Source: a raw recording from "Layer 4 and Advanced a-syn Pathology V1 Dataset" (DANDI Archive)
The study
Alpha-synuclein preformed fibrils, which seed Lewy-like aggregates, were injected into mouse primary visual cortex (V1), and neuronal calcium was imaged there in vivo to follow activity in layer 4 (3-6 months after injection) and, in a different mouse line, at an advanced stage of pathology.

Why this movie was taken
It is one of many recordings in the collection, a spontaneous activity run (metadata label spont02) in live Scnn1a-Cre:GCaMP8s mouse 1388, 4 months after injection. The file does not say whether this mouse got fibrils or was a control. GCaMP8s, targeted mainly to layer 4 excitatory neurons, brightens when they fire; it does not label aggregates. Left: two-photon fluorescence, fixed contrast. Right: same field, dF/F above each pixel's 30th percentile in this clip, 0% (black) to +116% (white); fine speckle is noise and embossed edges are tissue motion. The clip is 150 frames, 0.4 s apart (0-59.6 s), each averaging 4 raw frames taken at 10 Hz; it covers raw frames 610-1209 of 3000. Frames were rigidly aligned (largest shift 4 px), downsized and smoothed; bleaching was not corrected. Spatial scale is not recorded; the view may be rotated or mirrored. Nobody chose the clip for its content.

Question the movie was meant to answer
What spontaneous calcium activity, if any, do the labelled V1 neurons show, in which cells and when?

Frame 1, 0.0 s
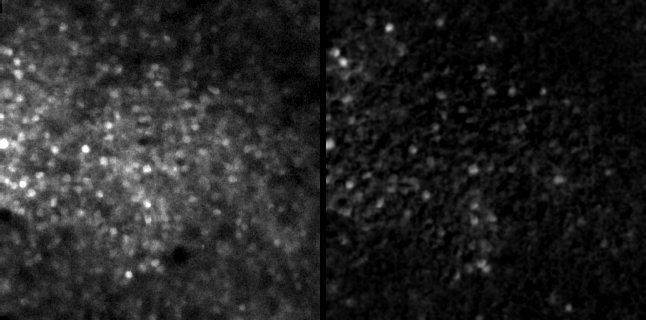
The labelled cells are mostly layer 4 excitatory neurons of mouse V1, small and densely packed, which receive thalamic drive and excite each other and the layers above. When one fires, calcium enters through voltage-gated channels and GCaMP8s brightens, rising quickly and fading as calcium is pumped out, so each 0.4 s frame sums a few spikes or a burst rather than resolving single ones. This run asks what the network does on its own. In other work alpha-synuclein fibrils seed aggregates that can disturb synapses and excitability, but this mouse's treatment is not stated and aggregates are unlabelled, so no effect of pathology can be read here.

At the start the population is sparsely active: about two dozen scattered somata stand above their own baseline in dF/F, most of them modestly, while most cells visible in the raw fluorescence stay near baseline. Active cells sit among silent neighbours, which argues against a synchronous network event at this instant. Several neurons that are bright in raw fluorescence barely register in dF/F, so their brightness probably reflects indicator level or steady calcium. The dim margins may hold fewer labelled cells or lie at a different depth, and the round dark gaps are probably blood vessels.

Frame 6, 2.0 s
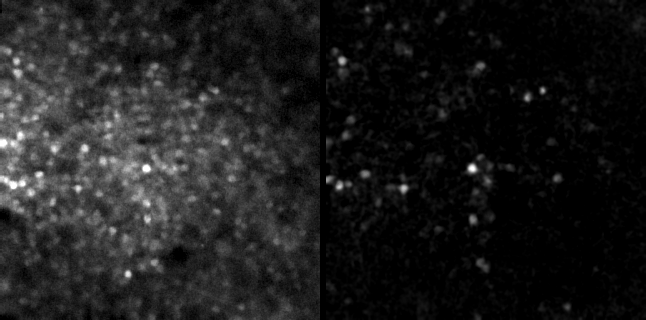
Activity passes to a smaller set of neurons, which fire harder while the rest of the population quiets. A central neuron, already raised at the start, climbs from about 0.8 s to become the strongest responder at 2.0 s. A rise spread over more than a second probably means continued spiking that loads GCaMP8s, since a single spike would peak within a frame or so. Around 1.2 s a neuron to one side of it and a small cluster near the dense edge of the labelled patch switch on together. The first of these peaks by 1.6 s and starts to dim, while the central cell still rises. Two neighbouring cells across the field also brighten, one before the other. Shared thalamic or recurrent input could explain the near-coincidence, but so could chance.

The diffuse signal between somata falls by 2.0 s while vessels and silent somata stay as sharp as before, so reduced neuropil activity is likelier than a focus change. The faintest spots at 0.0 s fade with the embossed texture and were partly tissue motion.

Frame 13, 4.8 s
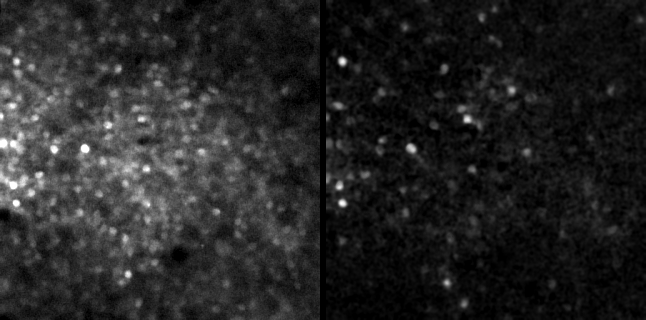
The active set turns over: the early responders wind down and a different group of neurons takes their place. The central cell is past its peak by 2.4 s and fades gradually, still at about 40% of its peak at 4.8 s. In other work GCaMP8s decays from brief firing within a fraction of a second to about a second, so this long tail probably reflects tapering spikes or slow clearance of a large calcium load.

After a lull around 2.8-3.2 s, a neuron between the central cell and the dense edge starts to rise at 3.2 s, is strong by 4.0 s and stays bright to 4.8 s. A cell near that edge, active since the start, dims to about 3.2 s, then brightens again to a peak near 4.4 s, consistent with a second bout of firing. A small group beside the central vessel-like gap builds from 4.0 to 4.8 s, while an edge neuron climbs sharply between 4.4 and 4.8 s.

These staggered onsets argue against one synchronous burst. Diffuse signal also rises at 4.8 s, probably from shared neuropil activity, since the silent tissue keeps the same appearance.

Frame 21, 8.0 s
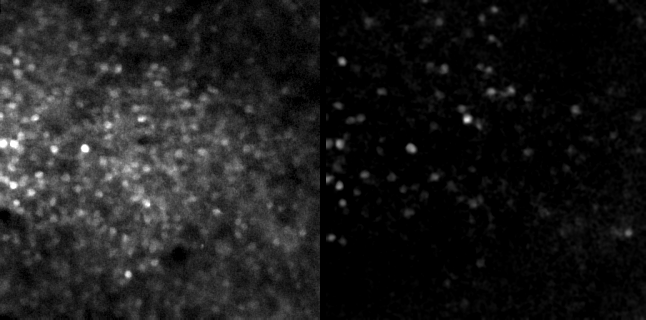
Firing is tapering across most of the strong responders, with a few new or renewed bouts. The neuron between the central cell and the dense edge stays bright through 6.4 s. It then declines but remains raised at 8.0 s, probably because it keeps spiking at a falling rate. An edge neuron dips at 5.2-5.6 s, peaks again at 6.0 s and is below half its peak by 7.6 s. The brightest cell beside the central vessel-like gap fades from 5.2 to 7.2 s, then brightens again at 8.0 s, suggesting renewed firing. The original central cell is back near baseline by 6.4 s.

At 6.4-6.8 s a diffuse patch below the field's centre brightens and is largely gone by 8.0 s. Because it is local, it may be neuropil activity in dendrites and axons, though out-of-focus cells or tissue motion could contribute. Even as the background falls at 8.0 s, scattered somata remain active, still without a synchronous burst.

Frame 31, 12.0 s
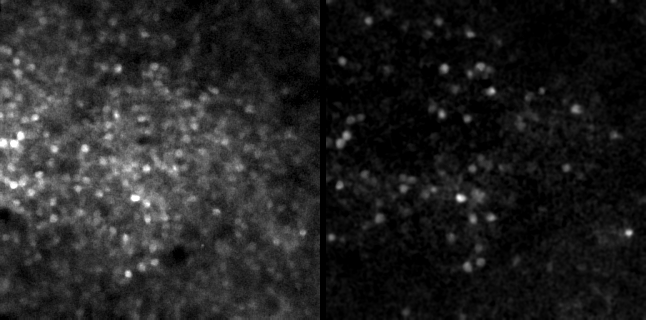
The active set turns over again, with firing passing from two long-lasting responders to cells on the other side of the central vessel-like gap. The neuron between the original central cell and the dense edge sinks almost to baseline by 11.2 s, ending a response that began near 3.2 s. That is much longer than a brief burst should leave GCaMP8s bright, so its firing probably tapered slowly. The cell that resumed beside the gap holds through 8.8 s, then subsides without going silent.

Across the gap, two neurons light up by 9.2 s, are strongest near 10.8 s and dim by 12.0 s. One of them is the original central cell, back for a second bout after nearly three seconds near baseline. A neighbour, barely raised at 10.8 s, is among the strongest by 12.0 s. This staggered recruitment could reflect local recurrent excitation, but independent firing would look similar. A far-edge neuron also brightens again at 11.2-12.0 s, suggesting a repeat bout.

The diffuse signal rises, falls by 10.0 s and returns without a matching burst across the somata. Silent tissue stays equally sharp throughout, which favours neuropil activity over a focus change.

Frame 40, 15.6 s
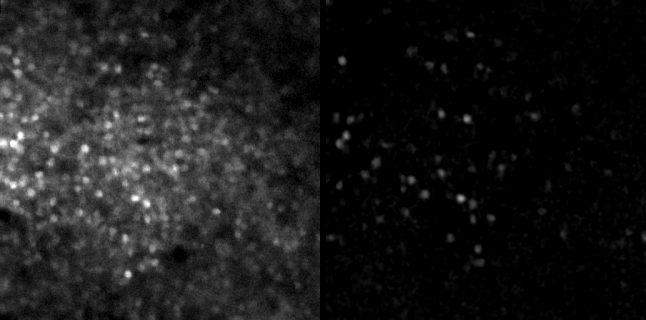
A local group of neurons now fires nearly together, the most coordinated recruitment so far, before activity ebbs across the field. The strongest neuron at 12.0 s stays bright through 14.4 s, probably by continuing to spike, while the far-edge neuron fades and one nearer the dense edge brightens at 12.8-13.2 s, then dims. By 14.4 s, mostly within the last frame or two, several somata strung between the dense edge and the strongest neuron rise sharply, including its immediate neighbour, with diffuse signal around them. Many cells elsewhere do not join, so this is not a field-wide burst; shared thalamic input or layer 4 recurrent excitation could produce it, as could coincidence.

The group is already fading at 15.2 s, consistent with brief firing followed by calcium clearance, while a cell near the central gap brightens independently. By 15.6 s nearly all active cells and the background dim together. Vessels and silent somata keep their sharpness, so this looks like a shared drop in somatic and neuropil activity rather than a loss of focus.

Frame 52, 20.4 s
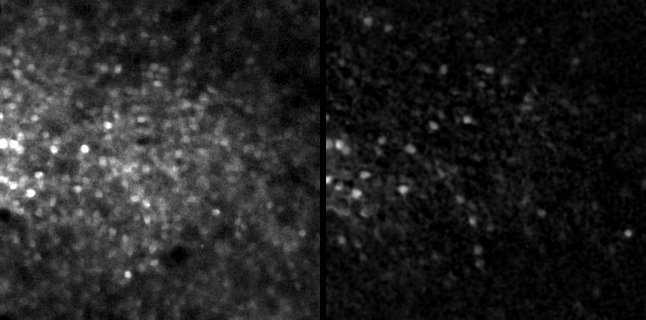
Firing passes from the coordinated group to a smaller set of neurons, after the population falls almost silent. The earlier group fades by 17.2 s, while two nearby neurons between the dense edge and the centre switch on together by 16.4 s and stay raised through 18.8 s. One of them is the long responder of 3.2-11 s, starting another bout. They outlast the expected GCaMP8s decay from a brief burst, so they probably keep spiking. At 17.2-17.6 s diffuse signal drops about 16% below its usual level and hardly any other soma is raised, while the pattern of vessels and silent somata stays the same. A shared fall in network drive therefore fits better than a focus change, though a brief overall loss of light cannot be excluded.

A neuron between this pair and an active cluster at the dense edge joins by 18.0 s, and another beside the small central gap peaks at 18.8 s; both then dim. By 20.4 s several other neurons near the dense edge rise together, and a lone cell across the field also strengthens. Shared input could recruit the edge neurons, but tissue motion there, marked by embossed borders, makes the surrounding diffuse rise unreliable.

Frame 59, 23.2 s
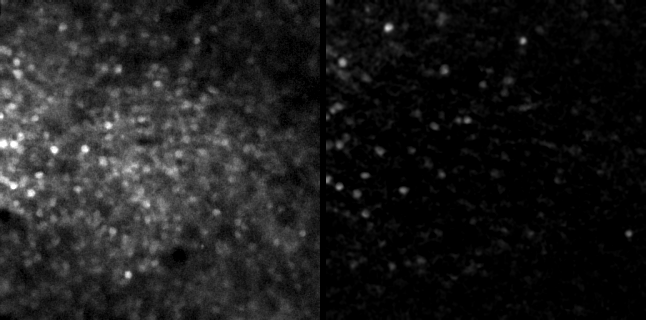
Firing shifts away from the cells active at 20.4 s toward neurons in the sparsely labelled margin and farther along the dense edge. A neuron beside the small central gap peaks near 21.2 s and declines over the next second or so. A previously quiet cell on the far side of the dense patch switches on at 20.8 s and is weak by 22.4 s, as expected of a short burst followed by GCaMP8s decay.

The new neurons start separately. A margin cell builds from 20.8 s to about 22.4 s and stays raised, probably through continued spiking. A dense-edge neuron rises by 21.6 s, and another margin cell jumps at 22.8 s and remains strong at 23.2 s. These staggered onsets again argue against a shared network burst.

The edge group and the lone cell across the field weaken. Diffuse signal drops across much of the field by 23.2 s; since silent tissue looks unchanged, reduced neuropil activity is the likelier cause.

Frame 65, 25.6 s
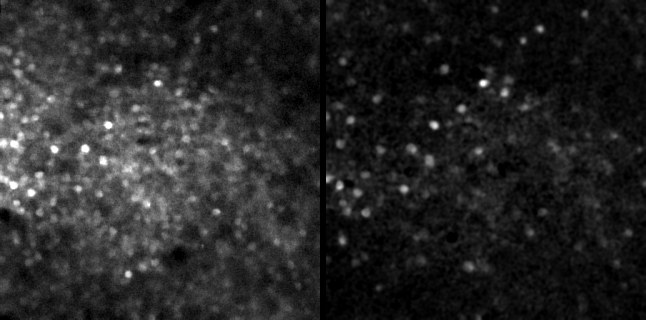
A loose group of neurons switches on within about a second and then keeps firing, a more sustained recruitment than the coordinated group near 14 s. A neuron at the border of the labelled patch jumps to the strongest signal between 23.2 and 23.6 s and stays bright through 25.6 s. The two neurons that switched on together at 16.4 s, between the dense edge and the small central gap, rise together again from 23.2 s and peak at about 24.0-24.4 s; a cell beside the gap joins them. Their shared onset on both occasions suggests common input or a connection between them, though two repeats could be chance. Persistence for over a second probably means continued spiking rather than GCaMP8s decay alone.

Neighbours join later: one beside the border neuron by 24.8-25.2 s, and another next to the early pair builds to 25.6 s. Shared input followed by layer 4 recurrent excitation could produce this order, as could independent firing. In the sparse margin, the neuron that jumped at 22.8 s fades by 24.4 s as another takes over. Diffuse signal rises and falls while these cells stay active, so focus changes cannot explain their responses.

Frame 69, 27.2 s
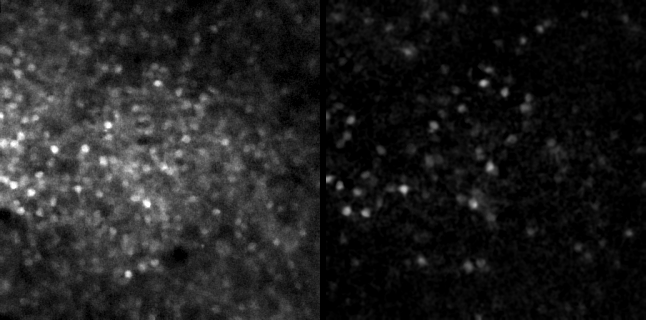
Firing passes from the loose group recruited near 24 s to two neurons deeper in the labelled patch, again one after the other. The first appears at 26.0 s, is strong by 26.4-26.8 s and eases only slightly by 27.2 s. The second is faint at 26.0 s and builds steadily to about 26.8-27.2 s, while a close neighbour fades. These multi-frame rises probably reflect repeated spiking, and the stagger fits either local recurrent excitation or independent firing.

A diffuse halo and weaker spots brighten around the first neuron. Tissue motion adds texture at 26.4 s, but the halo persists in the calmer frames that follow, so it probably includes local dendrites and axons or neighbouring out-of-focus cells.

The earlier group winds down unevenly: the border neuron declines slowly but stays raised, whereas the neuron between the dense edge and the small gap dims more. Meanwhile a dense-edge neuron strengthens. Background falls by 27.2 s without any change in the sharpness of silent tissue, so the dimming is probably reduced firing.

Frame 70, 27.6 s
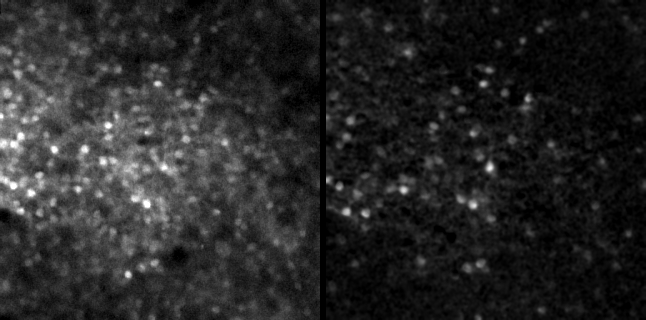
Firing carries on in the two neurons recruited since 26.0 s while a few close neighbours join, so this looks like local spread or turnover rather than a new network event. The later of the two climbs steeply and is now the strongest signal, which fits continued spiking. The earlier one also rises again, and an adjacent soma that was barely raised at 27.2 s brightens clearly as part of the surrounding halo weakens. This suggests that some of the halo was transient neuropil or out-of-focus signal. Recurrent excitation could recruit the neighbour, but one pairing cannot show that.

A neuron beside the small central gap also switches on within this single frame, in both raw fluorescence and dF/F, probably with a short burst. Meanwhile the border neuron holds at a lower level and a cell near it dims further, and several dense-edge neurons stay active.

Weak diffuse signal rises across much of the field with embossed vessel edges, so tissue motion could account for many of the faint extra spots.

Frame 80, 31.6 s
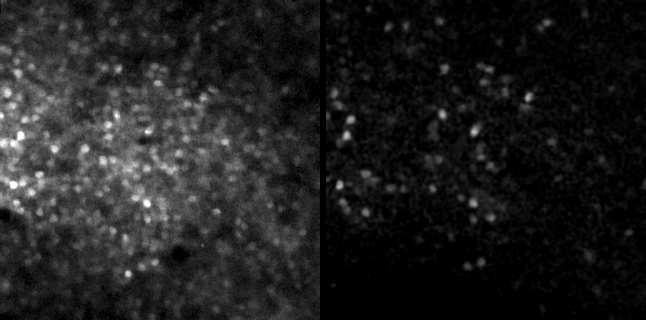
Firing moves to the small central gap and the dense edge as most of the cells strong at 27.6 s wind down. The leading neuron dims from 28.4 s and has lost about half its signal by 30.4 s, while a nearby cell deeper in the patch peaks at 28.4 s and declines slowly, probably still spiking. A neuron beside the gap rises sharply at 28.8 s, becomes the strongest by 29.6 s and holds to 30.8 s before easing, which suggests sustained firing.

At the dense edge, one neuron jumps over 28.0-28.4 s, and its immediate neighbour strengthens by 29.6 s and stays raised. That order could reflect recurrent excitation, or simply independent firing. The border neuron keeps fading, to about a fifth of its peak by 31.2 s, while two other cells along the same border carry on: one beside it peaks near 28.4 s and one farther out holds from 28 to 31.6 s. Activity at the border is thus handed between cells rather than renewed in one. By 31.6 s, two more cells in the patch are brighter.

Background falls from 30.4 s, most completely in the lower sparse margin, probably through less neuropil activity there.

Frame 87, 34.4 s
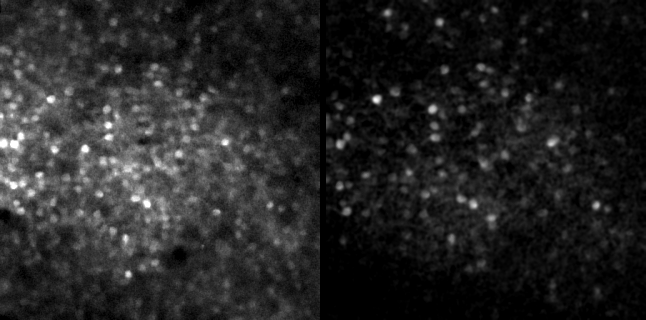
Firing passes from the neuron beside the small central gap to cells between it and the dense edge, then spreads into a more distributed set by 34.4 s. The gap neuron subsides by 32.8 s, as expected once its spiking falls and calcium clears. The pair that rose together at 16.4 and 23.2 s does so a third time: one builds from 32.0 to 32.8 s while the other switches on sharply at 32.4 s. Both then dim over about two seconds, probably with declining firing. A third shared onset makes common drive or mutual excitation likelier than chance. A cell in the sparse margin rises at 32.4 s and is still raised at 34.4 s, which suggests continued spiking.

A second wave begins by 33.6 s: a neuron near the dense edge climbs to become one of the strongest at 34.4 s, and another across the gap also builds. A previously weak neighbour of the early pair jumps at 34.4 s. Shared input could align these late rises, but their different onsets also fit independent firing. Diffuse signal strengthens with them, probably from neuropil, as silent tissue keeps its appearance.

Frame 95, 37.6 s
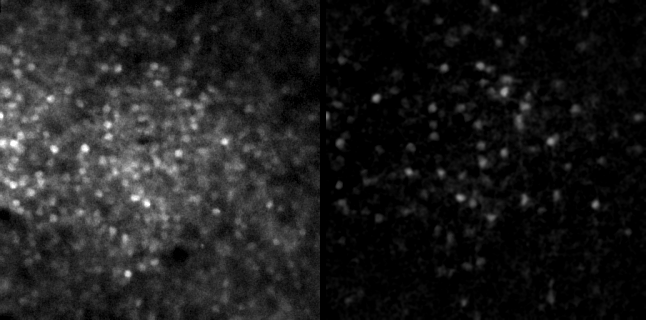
The second wave winds down without becoming a network burst, and firing shifts to cells on the far side of the labelled patch. The dense-edge neuron peaks at 34.8 s and is much weaker by 36.4 s, while the neuron across the gap peaks at 34.8-35.6 s and declines only gradually to 37.6 s. That slow fall probably reflects tapering spikes rather than GCaMP8s decay alone.

Three neurons then join separately. One in the lower part of that side builds from 35.6 to 36.4 s and stays raised. Another near the upper border of the patch appears sharply at 36.4 s and remains bright, and an elongated signal nearby strengthens by 37.2 s, perhaps from two overlapping cells. The margin neuron active since 32.4 s dims around 36.0 s, then brightens again by 37.2 s, suggesting a second bout.

Tissue motion at 35.6-36.4 s makes many weak spots unreliable. Background collapses at 37.6 s while vessels and silent somata look the same, so neuropil activity probably fell; the newly recruited neurons persist through it.

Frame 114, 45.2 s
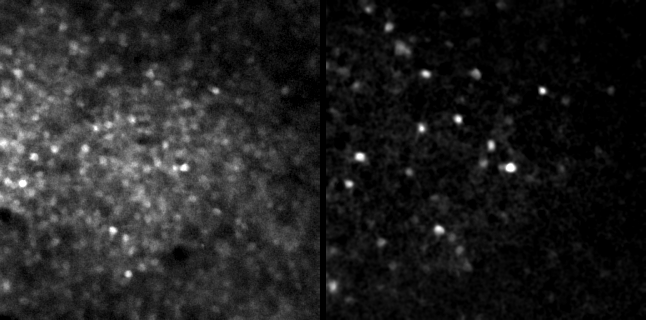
The population goes nearly quiet and then a different set of neurons switches on. The cells raised at 37.6 s mostly fade by 40.0 s, although tissue motion smears somata at 38.8 s and blurs the exact order. One neuron between the dense edge and the small central gap, the long responder of 3.2-11 s, then stands almost alone with a cell near the upper border. It is strong at 41.2-42.4 s and weak in dF/F by 44.0 s, probably another bout of repeated spiking. Diffuse signal is nearly absent from 41.6 to 44.0 s, as expected if most inputs are silent.

A dense-edge neuron leads at 43.2 s and one across the gap follows at 43.6 s; both persist as others join over the next two seconds. By 45.2 s the brightest cell is close to the second of these, and some seventeen neurons are clearly raised, about ten of them strongly, also in raw fluorescence. Nearly all the cells that fired earlier are now silent. Vessels, dim silent somata and a point-like speck keep the same size and contrast, so the imaging depth has not moved: this is a change in which neurons fire. Shared thalamic or recurrent drive could recruit such separated cells, but most neurons stay quiet.

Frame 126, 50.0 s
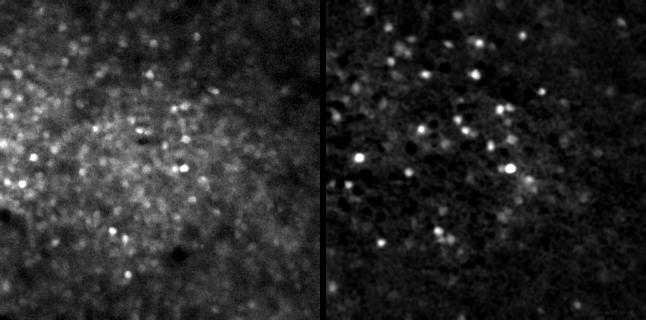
Instead of turning over, the active set now holds and grows. Most neurons raised at 45.2 s, including the brightest, stay high to 50.0 s, while the cell in the sparse margin dims and then recovers. Continued spiking must sustain such plateaus, since GCaMP8s would decay much sooner after a brief burst. The brightest neuron exceeds the top of the dF/F range, so its steady look does not show that its firing rate is constant.

Recruits join one after another: a neighbour of the neuron by the small central gap ramps up from 46.0 s, and a cluster across the gap builds from 46.8 s, so that about thirty neurons are raised by 50.0 s. Hardly any of the neurons that had traded activity before 43 s take part, and many fall below their usual earlier level; the long responder becomes the darkest spot at 50.0 s. As diffuse signal rises around them, other soma-sized dark spots probably mark cells that likewise stay silent amid active neuropil.

A depth shift would alter the silent tissue too, yet the speck, vessels and unchanging somata match those of the previous 40 s. One group of layer 4 neurons has replaced another, perhaps through competition by way of shared inhibition, or because input or arousal changed.

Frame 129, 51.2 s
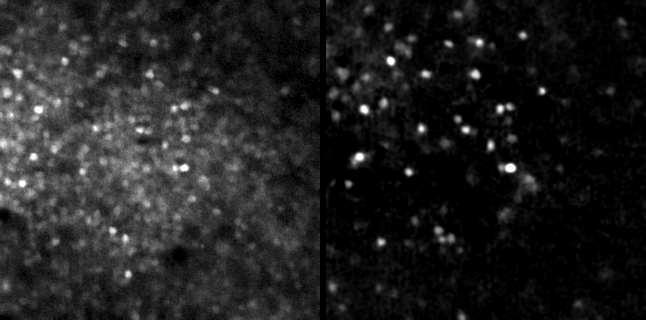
Fresh firing joins the long plateaus at the dense edge of the labelled patch. One neuron there, near baseline just before, switches on within a single frame between 50.0 and 50.4 s, in raw fluorescence as well as dF/F, and stays bright to 51.2 s. Such an abrupt rise beside steady neighbours is best explained by a spike burst followed by continued firing. A soma touching the bright dense-edge neuron also strengthens at 50.4 s, a nearby weaker cell builds to 51.2 s, and another neuron farther along strengthens over 50.0-50.8 s. This local clustering could reflect shared input or recurrent excitation.

Most plateau neurons hold, though a few, including one by the small central gap, dim. By 51.2 s diffuse signal has fallen across most of the field, so neuropil contamination cannot be sustaining the plateaus. Silent landmarks in the tissue are unchanged, so neither can a focus offset; the cells are probably still spiking. The neurons active earlier in the movie remain dark, now hard to tell from the falling background.

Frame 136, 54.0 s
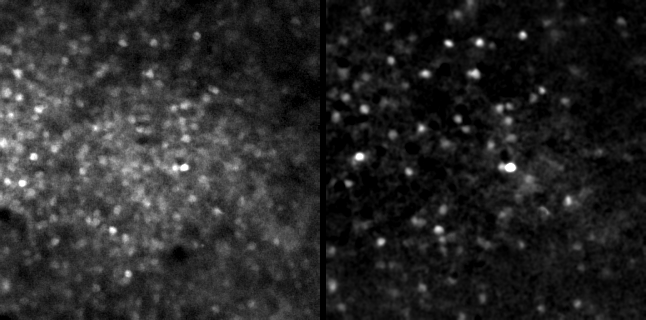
The long plateau begins to break up unevenly as a new neuron starts firing on the sparsely labelled side. Two bright neurons in the dense part of the patch dim most clearly between 52.0 and 52.8 s, in raw fluorescence as well as dF/F, as expected when spiking falls and calcium clears. The soma touching their bright neighbour fades with them but is partly back by 53.6 s. Several plateau cells around the small central gap also weaken, while the brightest neuron, its dense-edge counterpart and a few cells in the upper patch hold.

The new neuron emerges over 52.4-52.8 s and builds to 54.0 s, probably through repeated spiking. A cell near the plateau pair by the gap also strengthens modestly.

From 52.8 s fine diffuse texture returns, with dark soma-sized spots within it, one directly beside the brightest cell. Neuropil activity probably raises that background, leaving silent cell bodies dark against it. The tissue landmarks stay at the same depth, so the dimming of some cells beside steady neighbours reflects how each one fires.

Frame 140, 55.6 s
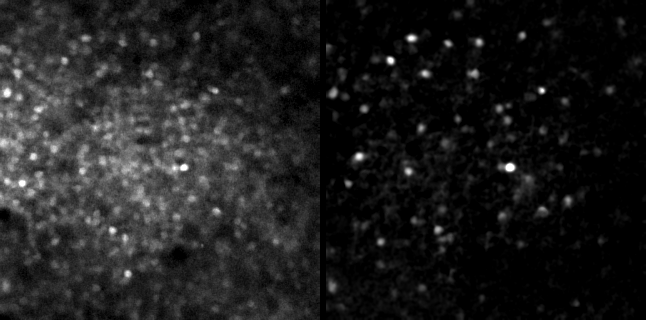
Fresh firing joins the remaining plateau in the upper labelled patch, while many older responders ease. One neuron there, already raised at 54.0 s, strengthens by 54.8 s; another, weak until then, climbs sharply from 54.4 to 54.8 s and is among the strongest at 55.6 s. A dense-edge neuron also brightens by 54.8 s and stays brighter in raw fluorescence, as does a cell where the patch meets the sparse margin. Their near-coincidence could reflect shared drive, but they are separated by neurons that do not join.

The brightest neuron stays above the top of the dF/F range, probably through continued spiking, whereas the soma touching it dims by 55.6 s. Several upper and lower plateau cells also fade. A diffuse patch beside the brightest neuron is strongest around 54.4-54.8 s, then weakens, perhaps from neuropil or an out-of-focus cell.

Field-wide background falls by 55.6 s, together with many of the plateau cells, which looks like a shared decline in firing and neuropil activity. A crescent along one bright soma points to a small lateral shift rather than firing.

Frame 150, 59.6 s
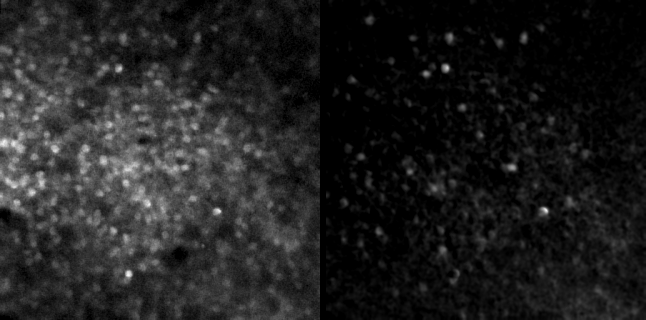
The long co-active plateau that began near 43-45 s finally breaks down, while one neuron starts firing and another holds. Most of the thirty-odd cells drop below half of their plateau between 55.2 and 57.6 s, at the dense edge and in the upper patch alike, and only about six are still clearly raised by 58.4 s. The brightest neuron begins to fall in raw fluorescence at 56.0 s and declines step by step, with roughly half of the displayed range left in dF/F at 59.6 s. That is slower than GCaMP8s decay alone, so its spiking probably tapered.

A collapse shared by so many separated cells, after onsets spread over several seconds, suggests that a common drive was withdrawn. The imaging plane did not simply return: the same landmarks were in focus before, during and after, and most of the neurons active before 43 s stay silent.

An upper-patch neuron appears by 58.4 s and builds to 59.6 s beside a fading neighbour, and the neuron bordering the sparse margin dims slightly, then brightens again, suggesting renewed spiking. Diffuse signal returns from 58.8 s, most broadly in that margin, probably from neuropil. The clip ends with sparse, asynchronous activity.

